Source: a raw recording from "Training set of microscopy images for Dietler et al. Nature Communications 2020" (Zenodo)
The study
The authors gathered phase-contrast images of live budding yeast (Saccharomyces cerevisiae, W303 background) to train YeaZ, a neural network that segments yeast cells. The whole collection includes normally growing, cell-cycle-arrested mutant and DNA-damaged cells, in glucose, galactose or raffinose.

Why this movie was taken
It is one of many recordings collected as training material, not a chosen example, and it may be uneventful. There is no designated control. Genotype, sugar, treatment and any stimulus times are not recorded for this file. Per the paper's general methods, cells grew in a CellASIC microfluidic chip in synthetic complete medium and were imaged at 60x. There is one greyscale phase-contrast channel and no fluorescent marker; bright rims around cells are phase halos. The single panel is 500 x 502 pixels at about 0.108 µm per pixel (inferred), so about 54 µm across. There are 30 frames in stored order, inferred to be time order; the interval, its regularity and the real start and end times are unknown, so rates cannot be given. The field is the authors' crop of a larger image (inferred from the file name). Contrast scaling is fixed; there was no registration, so whole-field shifts may be stage drift.

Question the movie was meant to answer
No biological question is recorded for this file. What, if anything, changes in the number, size, shape, internal appearance and arrangement of the cells across the frames?

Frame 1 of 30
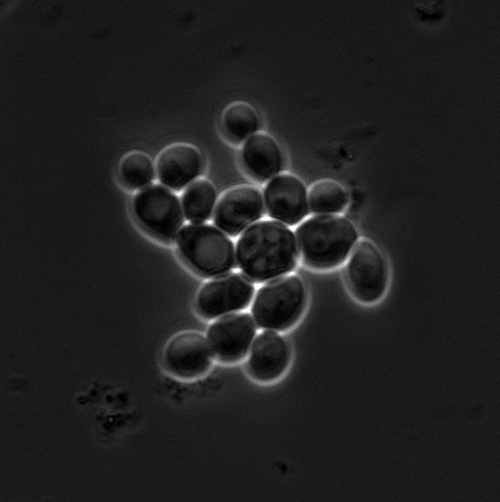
A small colony of budding yeast, about 18 cell bodies, lies pressed into a nearly single layer, probably descended from one or a few founders. Budding yeast divides asymmetrically: the mother keeps roughly its size while polarised actin and secretion build a bud at one site. After nuclear division, cytokinesis and septum digestion free the daughter, which usually must grow before budding itself. Daughters pushed out beside their mothers, with little motility to disperse them, would produce this branched cluster.

The cells here range from about 4 to 7 µm across, and the smaller bodies sit mostly at the cluster's edge, as expected of large buds or recent daughters. Phase contrast cannot show whether touching pairs still share cytoplasm. Several cells contain a smooth, rounded, paler compartment, most likely the vacuole, whose dilute contents retard light less than the protein-rich cytoplasm. The large central cell instead holds several pale compartments, probably a fragmented vacuole, which in other work accompanies bud inheritance, osmotic stress or ageing; one frame cannot choose among these. Cells are dense and intact, with no obvious lysis.

Genotype, sugar and treatment are unrecorded, so the coming frames test simply whether these cells bud, enlarge without dividing, or stay idle.

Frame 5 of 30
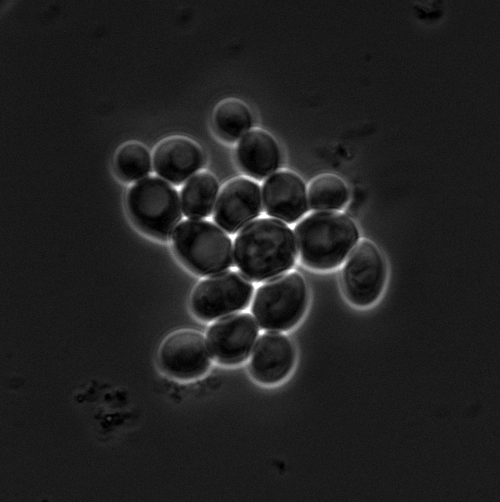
The colony adds volume without adding cells: I still count 18 bodies, with no new bud. Many cells enlarge, most clearly the oval cell just below and left of the large central cell, which lengthens by roughly 0.5–0.7 µm and gains about a fifth in outline area. The large left-hand cell and the small top cell also swell by more than a tenth, whereas the central cell barely changes. Turgor stretching a wall that is being remodelled and supplied with new material would do this. The upper left arm and the bottom right cell move outward beyond the whole-field drift, as expected if touching cells push one another apart. This argues against complete idleness, but cannot separate G1 growth, bud enlargement or arrest with continued growth.

Vacuoles change faster than cell outlines. The large one in the left-hand cell stays round, the one left of the central cell is briefly notched at frame 3, and the upper left cell gains a clear round compartment by frame 3. The central cell's separate lobes persist through frame 4, then look more convoluted and connected, perhaps from fusion, though rotation or focus could produce the same view.

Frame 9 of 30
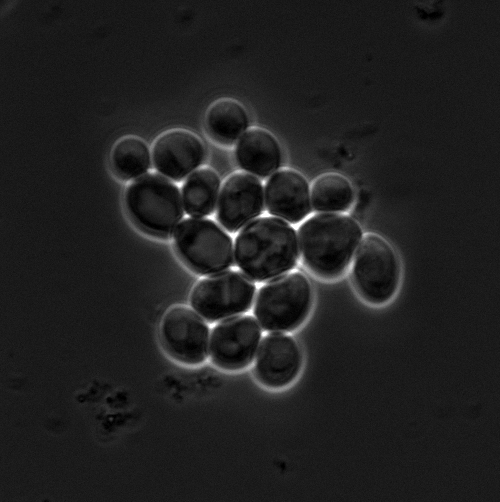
The colony keeps enlarging and rearranging its existing cells without visible budding; I still count 18 bodies. The large cell right of centre lengthens by up to about 1 µm, mostly toward its free side, and its oval neighbour moves outward roughly 1.5 µm, far beyond the slight drift. Growth probably pushes these touching cells apart.

The lower-left cell behaves differently: it swings about 2 µm inward by frame 7, nests against a second neighbour, then stays there. That fits steric or adhesive packing after its attachment loosened, perhaps through septum digestion. Pivoting about an intact bud neck or a passive push by flow remains possible, so this is not proof of division.

The small wedged cell shows a distinct round compartment, probably a vacuole, from frame 6 onward. Discrete lobes reappear in the central cell at frame 6 and then look convoluted again, weakening my earlier suggestion of lasting fusion: its multilobed vacuole may simply be shifting or turning through focus.

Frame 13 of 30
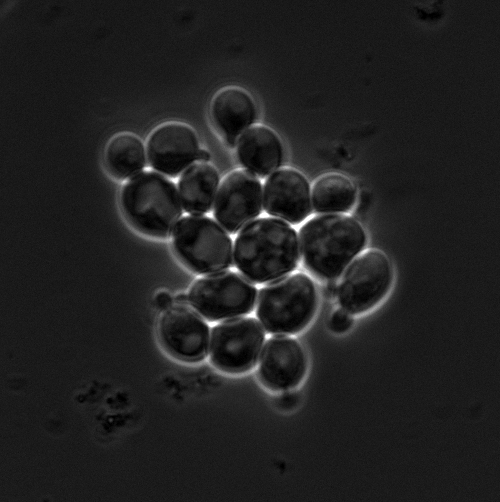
At least six cells now start buds within a few frames of one another, so the earlier enlargement was probably largely G1 growth toward Start. The lower-left and right-hand oval cells lead, with small projections by frame 11. Buds follow on the upper-left, bottom and large right-of-centre cells, and the top cell draws out a tip. A second small body beside the lower-left bud probably belongs to the adjacent oval cell. The oval cell's bud reaches about 2 µm across by frame 13. Underneath, Cln-Cdk1 activity typically lets Cdc42 polarise actin and secretion at one cortical site.

Such clustering is striking because daughters normally bud later than mothers; release from a shared arrest or a nutrient shift might explain it, but neither is recorded.

The oval cell swung inward by frame 10, just before budding. Rebudding makes an intact neck unlikely for the earlier lower-left swing. The large right-hand cell's vacuole becomes multilobed before its bud appears, consistent with preparation for inheritance, but the central cell is lobed without a visible bud.

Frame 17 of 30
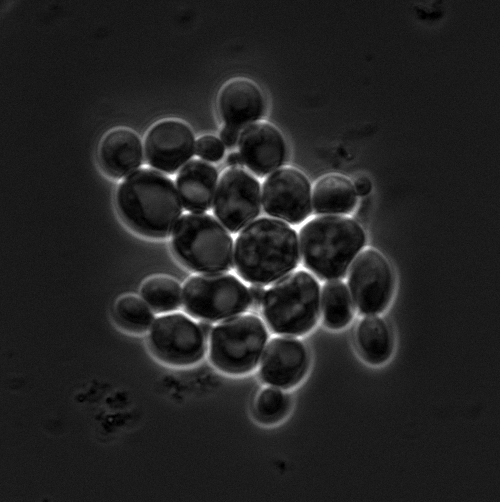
The colony is now putting its growth into buds while most mothers hold their size, as expected when polarised secretion delivers new membrane and wall mainly to the daughter. The right-hand oval cell's bud lengthens from about 2 to 5 µm. The large right-of-centre cell's bud nearly matches it, and the paired lower-left buds reach about 4 µm. Their oval forms fit early tip-directed growth, although crowding by neighbours may contribute. As the buds fill out, they spread the cluster's edge and turn the right-hand oval mother more upright.

More cells join in: the small right-hand cell has a distinct bud by frame 16, and by frame 17 three small bodies occupy gaps between cells, probably new buds with uncertain mothers. One touches the central cell, so that cell may no longer be unbudded. This spread of bud sizes softens my suggestion of shared release: entry is clustered, not simultaneous. Constricted necks remain, but separation cannot be judged.

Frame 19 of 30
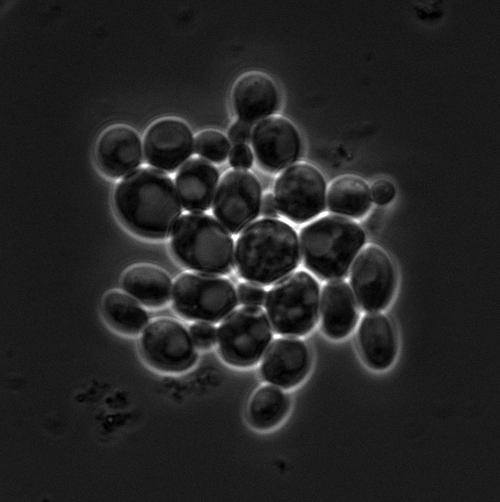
Bud growth now sets the colony's shape, and budding is still spreading: I count about 30 bodies, the original 18 plus about 12 buds. The newest bud, a faint trace at frame 18, is clear by frame 19 between the upper middle cell and its right-hand neighbour. Wedging by it and the growing gap buds probably explains why the upper-right cells and the top pair move outward by about 1.5 µm while the background stays put.

The two lower gap bodies now reach nearly 3 µm, confirming that they are buds. A yeast normally carries one bud at a time, and the adjacent oval and lower-left cells already seem to have theirs, so the bottom-centre cell is a likely mother. The bud just beneath the central cell could belong to the central cell or to the large cell below and right of it, which touches that bud and has no other assigned to it: the bud on its far side grew from the tapered tip of the large right-hand cell. Older buds still lengthen, by about 1 µm, and no separation is evident.

The large right-hand cell and the upper middle cell replace several lobes with one broader pale compartment by frame 18–19. Vacuole fusion is plausible, but rotation could mimic it; the central cell stays multilobed.

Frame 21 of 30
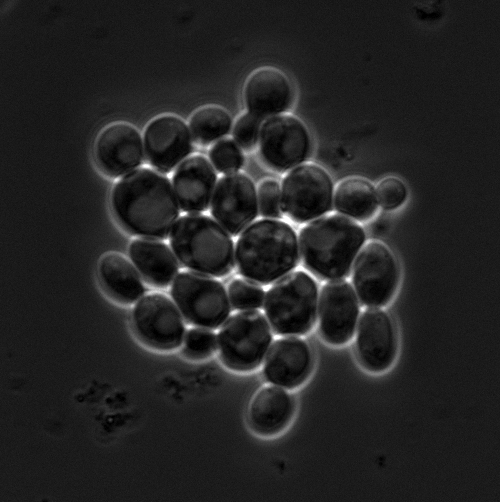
The colony is repacking as its young buds swell; I still count about 30 bodies, with no clear new bud. At the lower left, the lower-left mother and its bud shift by about 2–3.5 µm while the background stays put. The oval mother beside them mostly pivots in place, and its bud swings about 2.5 µm and folds into the notch beneath the large left-hand cells. Coordinated turning suggests still-joined pairs, probably levered by the widening gap bud beside the lower-left mother.

The dark bud atop the upper middle cell grows from about 2.5 to 3.5 µm. Between frames 20 and 21 it shifts sideways as the upper-left cell's own bud, just above it, swings outward roughly 2 µm about its nearly stationary mother, after little movement in the previous step. Slow growth may load crowded contacts until they slip. The newest gap bud elongates along its channel, and since the upper middle cell already carries a bud, its right-hand neighbour is a likelier mother, though the central cell is possible.

The upper middle cell's single vacuolar compartment breaks into smaller lobes again, weakening my suggestion of lasting fusion there.

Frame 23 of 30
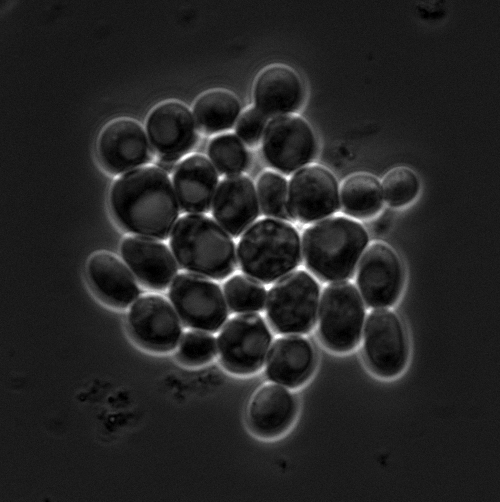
The younger buds are now the colony's main source of expansion. The bud atop the upper middle cell widens from about 3.5 to 4.5 µm, and the upper-left cell's bud above it moves outward about 0.7 µm per frame while the background barely shifts. That bud's mother follows by about 0.8 µm, mainly by frame 23, so the push probably passes along the mother–bud pair. This outward motion looks steadier than the slip I suggested earlier.

A small dark body appears by frame 23 where that arm lifts away from the row beneath. It may be a new bud, but a cell edge exposed by the movement could look similar. The far-right bud reaches about 4 µm, and the gap buds thicken too. The newest one stays closely apposed to its right-hand neighbour, modestly favouring that cell as mother, but thin new outlines now lie along their shared border, so another small body may be growing there.

The bottom-centre cell's lobes give way to one dominant round vacuole, while those of the large cell below and right of the central cell become finer: vacuolar form is not changing in unison. No separation is evident.

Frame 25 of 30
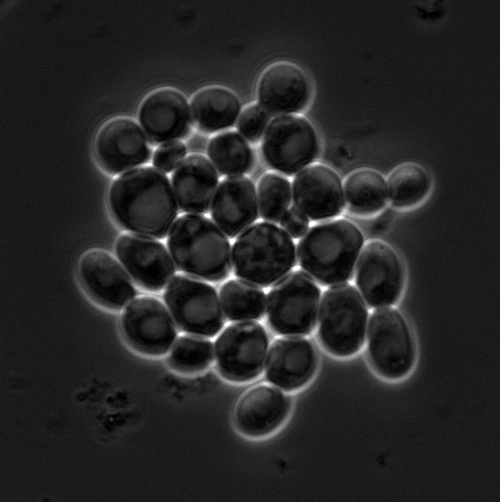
Two more buds come into view, so budding is still spreading and I now count about 32 bodies. The dark body beneath the upper-left arm becomes a distinct cell about 3 µm across, which settles my earlier doubt that it was only an exposed edge. As it fills the gap, the arm cell above moves outward about 1.7 µm over both steps while the background stays nearly fixed, so the bud probably wedges it away.

The second body, nearly 3 µm long, fills out between the central cell and its two upper-right neighbours, where only narrow outlines lay before. It probably grew squeezed in that cleft or partly out of focus, so its clear appearance need not mark bud emergence. The large right-hand cell already has a bud, so the central cell or the upper-right neighbour is a likelier mother.

A first hint of division appears at the large right-hand cell. The neck to its bud gains a thin dark line across it by frames 24–25. In other work a darkened neck in bright field sometimes marks cytokinesis [PMC10371227], so this may be a septum, although cells that merely touch can show a similar line. The far-right bud enlarges to about 4.5 µm, and the bottommost bud pivots while still touching its neighbour. The fine lobes in the cell below and right of the central cell give way to one broad pale compartment, consistent with vacuole fusion or a focus change.

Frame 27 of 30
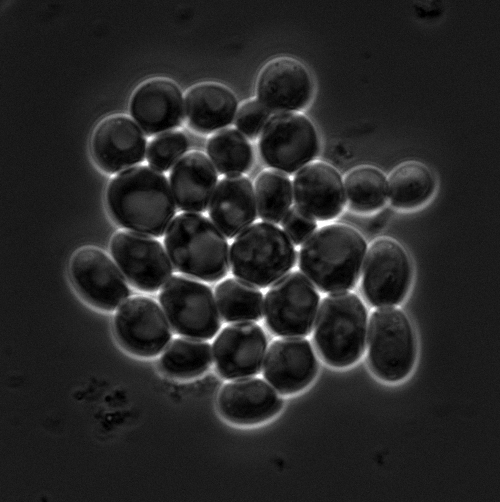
The colony expands through its existing buds, and several early-budding mothers now start enlarging again after holding their size through most of bud growth; I still count about 32 bodies. The right-hand oval, large right-hand, bottom and lower oval mothers each gain roughly 5–9% in outline area. The central and upper-right cells hardly change, so this is not a general focus effect. A return of growth to mothers would fit bud growth ending or a new G1 after division, but neither is reported directly.

The bottommost bud flips between frames 25 and 26: its long axis turns nearly flat, it moves about 1.5 µm inward to nest against the bottom-centre cell, and it then stays put. This resembles the early lower-left swing. Septum digestion may have freed it to settle by adhesion or close packing, but pivoting about an intact neck remains possible, since it still touches its apparent mother.

The two buds that appeared most recently reach about 4 µm (beneath the upper-left arm) and 3–3.5 µm (beside the central cell). The first probably pushes the arm cell above it out by another 1.2 µm. The second probably wedges its larger neighbours apart, as a cleft opens beside it and the large right-hand cell moves about 0.9 µm.

The cell just below and right of the central cell loses its broad pale compartment and shows lobes again, weakening the case for lasting vacuole fusion there.

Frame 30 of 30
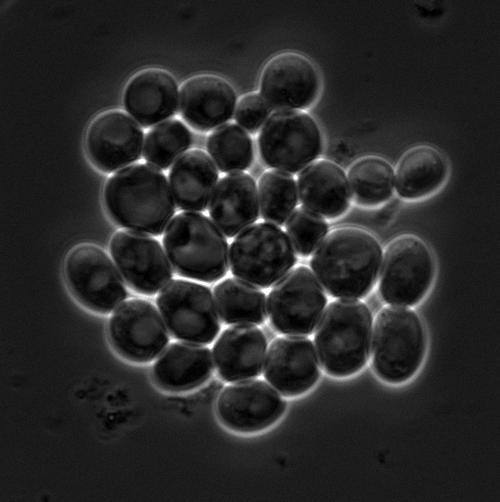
The colony ends by enlarging buds and mothers together; I still count 32 bodies and no new ones. Early-budding mothers keep regaining size: since frame 25 the right-hand oval, large right-hand and bottom mothers have each grown by roughly 15–20% in outline area, and none visibly rebuds. The bud beside the central cell grows from about 3–3.5 to 4.5 µm. As it widens the cleft, the large right-hand mother moves outward about 1.5 µm and the oval mother beside it about 2 µm, steadily and far beyond background drift. Both keep end-to-end contact with their buds. The large right-hand cell's neck still carries the dark line across it, so that pair may have formed a septum without coming apart.

The top cell differs: it grows by another tenth while its own bud stays under 4 µm long, so most new surface there goes to the mother. The cell beneath it and the small upper-left cell also keep enlarging without a visible bud.

The small far-right cell and its bud, after little movement, pivot sideways together by 1–2 µm in the last step, probably from released crowding, though flow could do this. Vacuoles remain unsynchronised: the cell left of centre gains one broad compartment while the large right-hand mother becomes lobed.

Overall, 18 bodies became 32 through clustered budding. This excludes lasting G1 arrest for most cells, but completed division remains unproven.

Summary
Budding yeast alternates between unbudded growth, when a cell enlarges toward Start, and budded growth, when polarised secretion sends most new wall and membrane into one daughter. This colony moved largely from the first phase to the second. In frames 1–9 its 18 bodies enlarged without visible budding. At least six buds emerged by frame 13, and recruitment continued to about 30 bodies by frame 19. The last two buds were distinct by frame 25, giving 32 bodies that persisted to frame 30. Early-budding mothers held their size from about frame 13 to 23, then grew again, by about 17% in outline area by frame 30. As buds filled, they probably wedged neighbours apart, turning a branched cluster into a broader, mostly single-layered sheet whose crowded cells took on polygonal outlines. Some cells slid steadily outward; others pivoted abruptly (lower-left cell by frame 7, bottommost bud at frames 25–26). Vacuoles shifted independently between single and lobed forms. No lysis was evident. Frame interval is unknown, so only order, not rate, can be stated.

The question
The movie answers the descriptive question clearly for number, size and arrangement, and partly for internal appearance. Visible bodies rise from 18 to 32 through budding (frames 11–25). The original cells grow throughout: their summed outline area rises by about 28% from frame 1 to 13 and by about 24% more by frame 30. The later gain comes mainly from still-unbudded cells and, after frame 23, from mothers. Buds nevertheless supply most expansion after frame 13. Many buds begin small and round, lengthen to ovals by frames 17–19, then broaden. The cluster spreads and repacks throughout, most clearly between frames 13, 19 and 30. Vacuolar compartments change, but focus and rotation could mimic fusion or fragmentation. The movie cannot prove that buds separated, although one neck gains a dark cross-line at frames 24–25. It also cannot show which mother made each hidden bud, or what genotype, sugar or treatment shaped this behaviour.

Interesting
1. Budding is clustered (frames 11–19), after none in frames 1–9, and some buds match or exceed their mother's outline without visible rebudding: the lower right bud measures about 6 × 8 µm by frame 30. A sibling recording (crop 3) also starts several buds at frames 10–13, favouring a shared cue if the crops share timing, and one of its mothers rebuds about ten frames later. Another (crop 1) already carries a bud at frame 1, so a universal G1 arrest is unlikely. This could mean a shared release or nutrient shift, followed here by delayed mitosis or by G1 growth after division; the mothers' regrowth after frame 23 fits the latter. The pattern is fairly certain, its cause is not. Whi5, histone and Myo1 reporters with a known medium history would test it.

2. The central cell keeps a multilobed vacuole, little size change and no confidently assigned bud, while other vacuoles fluctuate. It may be an old mother or under vacuolar stress. Persistence is moderately certain, ageing speculative. FM4-64 z-stacks and bud-scar staining would test it.

3. The top cell's bud stays under 4 µm long from frame 21 to 30 while the mother's outline grows by over a third. Growth may have turned from the bud to the mother, though a bud tilted out of plane would look smaller. The difference is fairly certain, the reason is not. Polarity and secretion markers (Cdc42, Sec4) would test it.

4. The lower-left cell and bottommost bud swing suddenly, then nest. Septum digestion may release stored crowding force, but necks may simply pivot. Confidence is low. Septin and membrane markers, *cts1* mutants and flow controls would distinguish these.

